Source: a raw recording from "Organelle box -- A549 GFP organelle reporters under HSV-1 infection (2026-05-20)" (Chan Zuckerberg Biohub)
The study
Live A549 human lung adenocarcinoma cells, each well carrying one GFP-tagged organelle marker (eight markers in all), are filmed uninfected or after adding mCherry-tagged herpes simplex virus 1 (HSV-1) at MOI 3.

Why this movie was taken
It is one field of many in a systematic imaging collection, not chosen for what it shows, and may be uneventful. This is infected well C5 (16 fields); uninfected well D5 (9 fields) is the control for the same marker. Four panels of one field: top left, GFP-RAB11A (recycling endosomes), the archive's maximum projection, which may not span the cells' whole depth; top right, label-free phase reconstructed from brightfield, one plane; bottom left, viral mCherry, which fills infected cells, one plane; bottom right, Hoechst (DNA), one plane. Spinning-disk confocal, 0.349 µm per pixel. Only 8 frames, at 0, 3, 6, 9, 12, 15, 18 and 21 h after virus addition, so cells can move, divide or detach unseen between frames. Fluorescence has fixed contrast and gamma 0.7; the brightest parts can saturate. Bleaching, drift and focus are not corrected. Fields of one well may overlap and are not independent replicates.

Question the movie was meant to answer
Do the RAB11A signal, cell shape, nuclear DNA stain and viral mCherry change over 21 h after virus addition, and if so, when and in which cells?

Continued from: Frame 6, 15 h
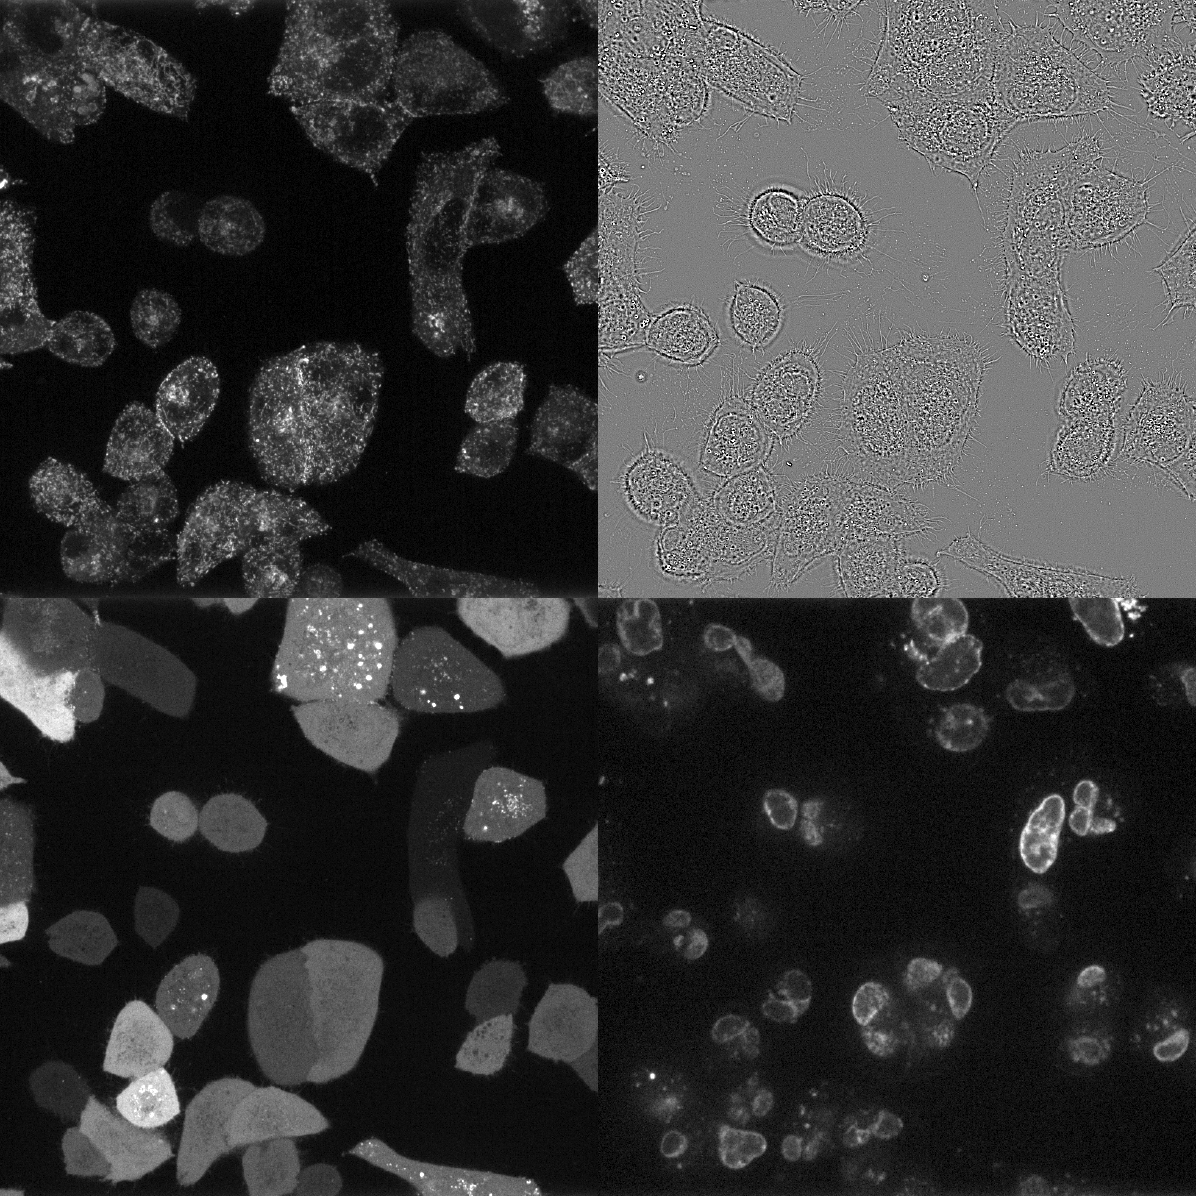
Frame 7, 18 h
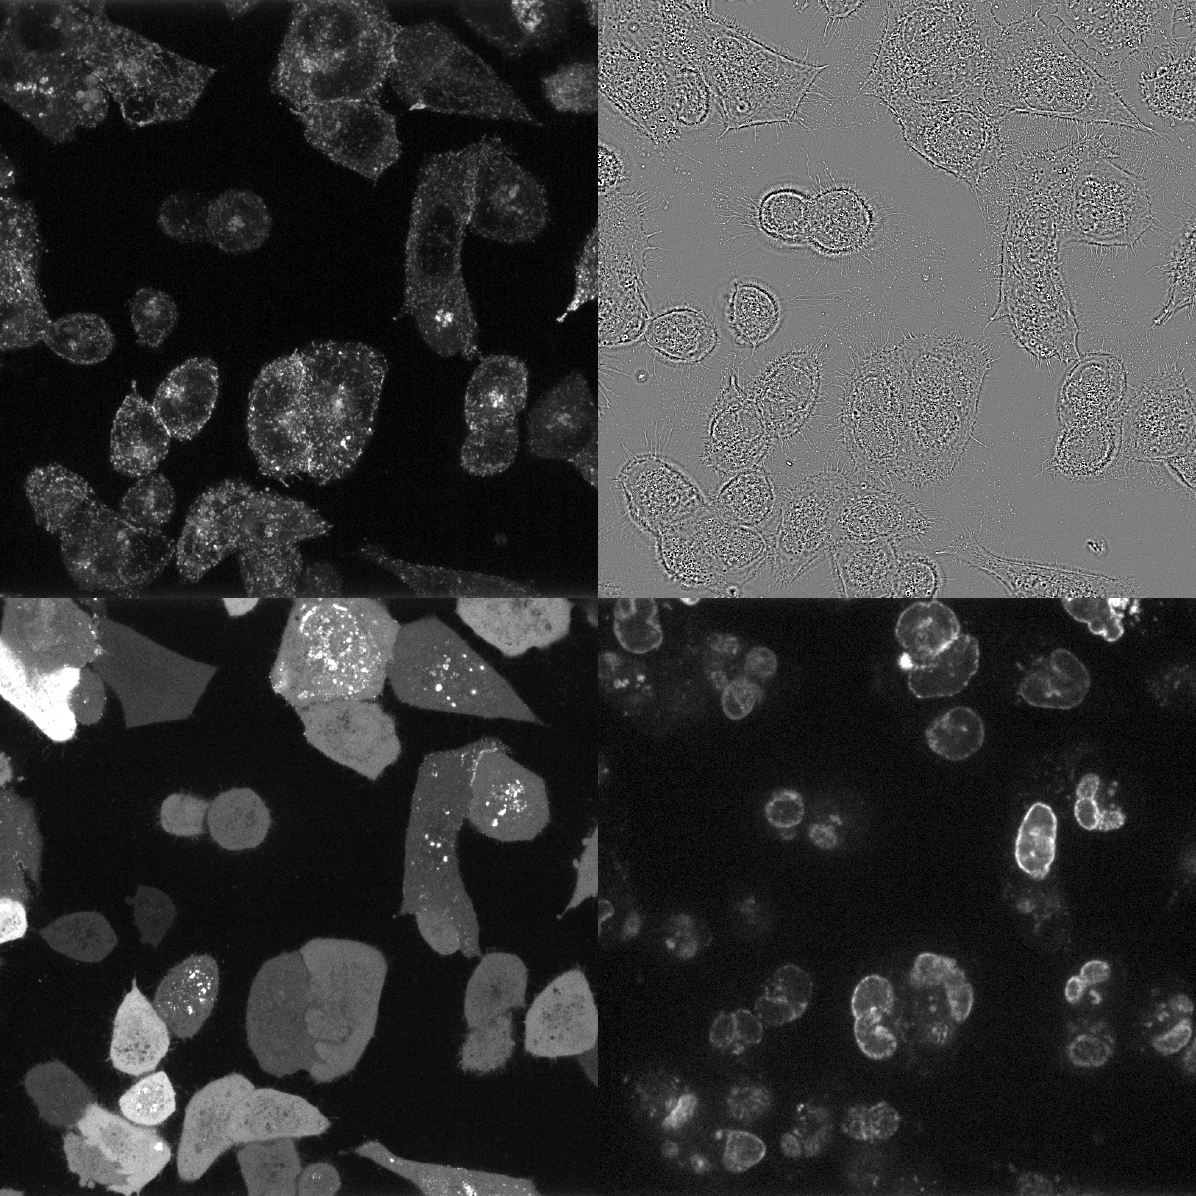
The infected cells are now deep in viral protein production, and some are spreading again. The late cell beside the upper gap has brightened about fivefold and gained puncta, while mCherry lines its contact with its neighbour. In the Hoechst-granule cell, a few large puncta have given way to many smaller ones, some curving around the nucleus, probably vesicles or protein assemblies being redistributed.

That cell's pointed neighbour and the elongated cell with thread-like RAB11A have extended broad, angular margins, so contraction is partly reversible even with rimmed chromatin. Several rimmed nuclei are enlarging: the pointed neighbour's has opened into a larger oval, and one below the granule cell has grown from about 270 to 320 µm² in section. HSV-1 is known to swell nuclei as replication compartments expand (PMC6832731), though flattening could add.

In a small rounded pair the dim partner has brightened about 2.5-fold while the bright one has hardly changed; late synthesis explains this without fusion. The large pair keeps its step across a now interdigitated border.

RAB11A is now gathering into compact, often juxtanuclear clusters in many infected cells, a shift also seen in two other infected fields but not in uninfected ones. HSV-1 takes envelope from recycling endocytic membranes and depends on RAB11 (PMC8262985), so these may be remodelled recycling compartments, but the movie does not show virus there.

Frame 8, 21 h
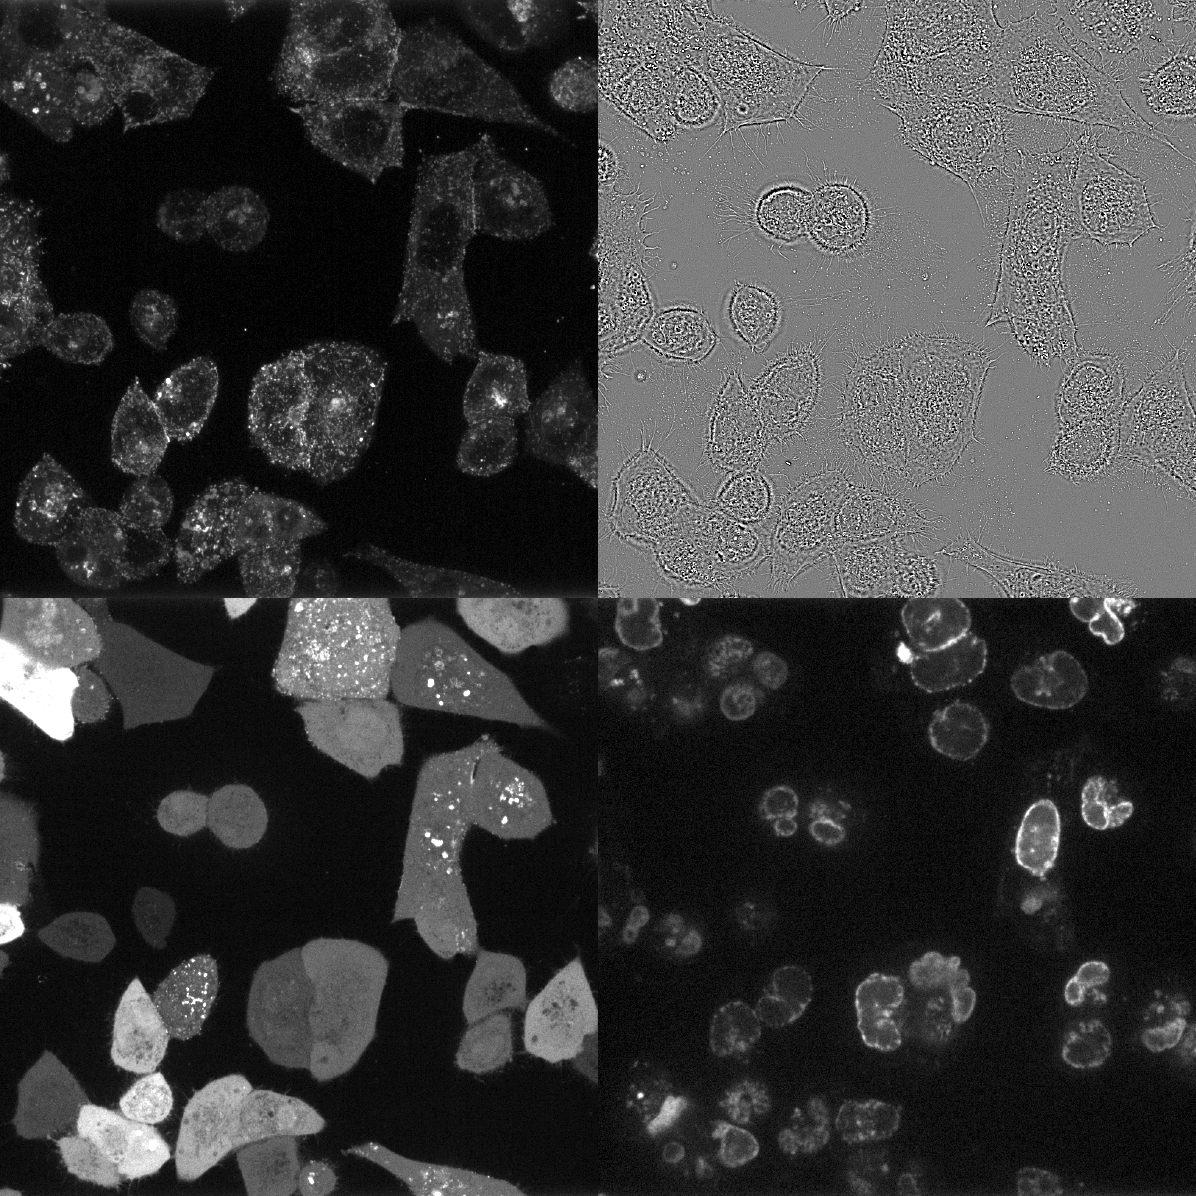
The last laggards have caught up in viral protein, and a few neighbours may be fusing. The late cell beside the upper gap has brightened by about half, so its mCherry now matches its neighbour's across a border where only a short dark slit remains. The brighter cell at its lower end has also nearly merged in level. Fusion pores opened by viral glycoproteins could do this, but the neighbour has barely changed and the lower cell has itself brightened, whereas a donor sharing its cytoplasm should dim. Catch-up synthesis is therefore sufficient, and RAB11A still marks much of the upper contact, so membrane probably persists there. The compact RAB11A cluster in the lower cell has loosened. The large pair has smoothed its border and keeps its mCherry step, now about 1.3-fold against twofold at 9 h.

Re-spreading continues: the small pair near the late cell and the formerly blebbing cell now have angular margins. The Hoechst-granule cell has spread puncta throughout its cytoplasm, and its pointed neighbour contains ring-like mCherry structures, probably vesicles. Most nuclei keep rimmed chromatin, and the one below the granule cell is now about 380 µm² in section, roughly twice its size at 9 h. Compact RAB11A clusters persist in many infected cells, though not in all.

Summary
The infected A549 sheet contracts, makes viral protein, and partly re-spreads. HSV-1 is known to replicate in the nucleus and to displace host chromatin. At 0 h the cells are spread, mCherry-negative and in interphase. Narrow clefts appear at 3 h. By 6 h most cells have shrunk onto retraction fibres while only a few show faint mCherry; cell cover falls from 83% of the field at 0 h to 61% at 6 h and 46% at 9 h, then stays flat. Uninfected cells instead spread and divide until their gaps largely fill. Expression is strong but uneven at 9 h and reaches most cells by 12 h. By then many nuclei have chromatin rims around darker interiors, consistent with replication compartments, and several later enlarge. One cell that stayed spread kept filled chromatin at 12 h, then became rimmed at 15 h while its mCherry was faint. From 15 to 21 h some cells regain angular margins, mCherry gathers into puncta in a subset, and RAB11A gathers into compact, often juxtanuclear clusters in many cells. At 21 h some neighbours match in mCherry, through catch-up synthesis or possibly fusion.

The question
All four change. mCherry is barely detectable at 6 h, strong in many cells at 9 h, and in nearly all by 21 h. Cell shape changes in most cells between 3 and 9 h, largely before clear mCherry, and partly recovers in some from 15 h. Nuclear stain shifts from textured to rimmed, possibly from 6 h in one cell and in many by 12 h; the late cell changes between 12 and 15 h. RAB11A stays mostly punctate, with lines along some contacts by 12 h; strongly clustered area rises from about 0.1% of cell area at 0 h to 1.4% at 21 h, mainly after 15 h and unevenly between cells. Three uninfected fields of D5 show neither the contraction nor the clustering (0.15% or less at 21 h), and two more C5 fields show both. The changes therefore go with the infected well, though one well per condition cannot exclude a handling difference. Overall RAB11A brightness cannot be judged because bleaching and focus are uncorrected.

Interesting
1. Contraction comes before detectable mCherry (6 h), and the cell that stayed spread expressed late. Rounding may need only entry or early viral genes. The order and the absence of contraction in uninfected fields are fairly certain; which viral step causes it is not. Compare mock inoculum, UV-inactivated virus and a viral polymerase inhibitor, with frames every 10 minutes.

2. RAB11A clusters form late, after contraction has ended at 9 h, so rounding alone does not explain them. HSV-1 uses recycling endocytic membranes for its envelope and depends on RAB11 (PMC8262985), so they could be envelopment sites or merely collapsed recycling compartments. The clustering is fairly certain, its role unknown. Stain for viral glycoproteins, capsids and a centrosome marker.

3. The late cell and its neighbours match in mCherry at 21 h, yet the large pair keeps a step that narrows from twofold at 9 h to 1.3-fold. Confidence in fusion is low, because no partner clearly dims and a membrane line remains. The two-nucleus granule cell at 12 h is another candidate. Photoconvert one partner's cytoplasm, or use virus lacking glycoprotein B after complemented entry.

4. Only some cells form bright mCherry puncta, and brightness does not predict which: several bright cells stay diffuse. Puncta could be acid-resistant mCherry in lysosomes or viral protein assemblies. Their presence is certain, their identity unknown. Test with LAMP1 and capsid staining and correlative electron microscopy.

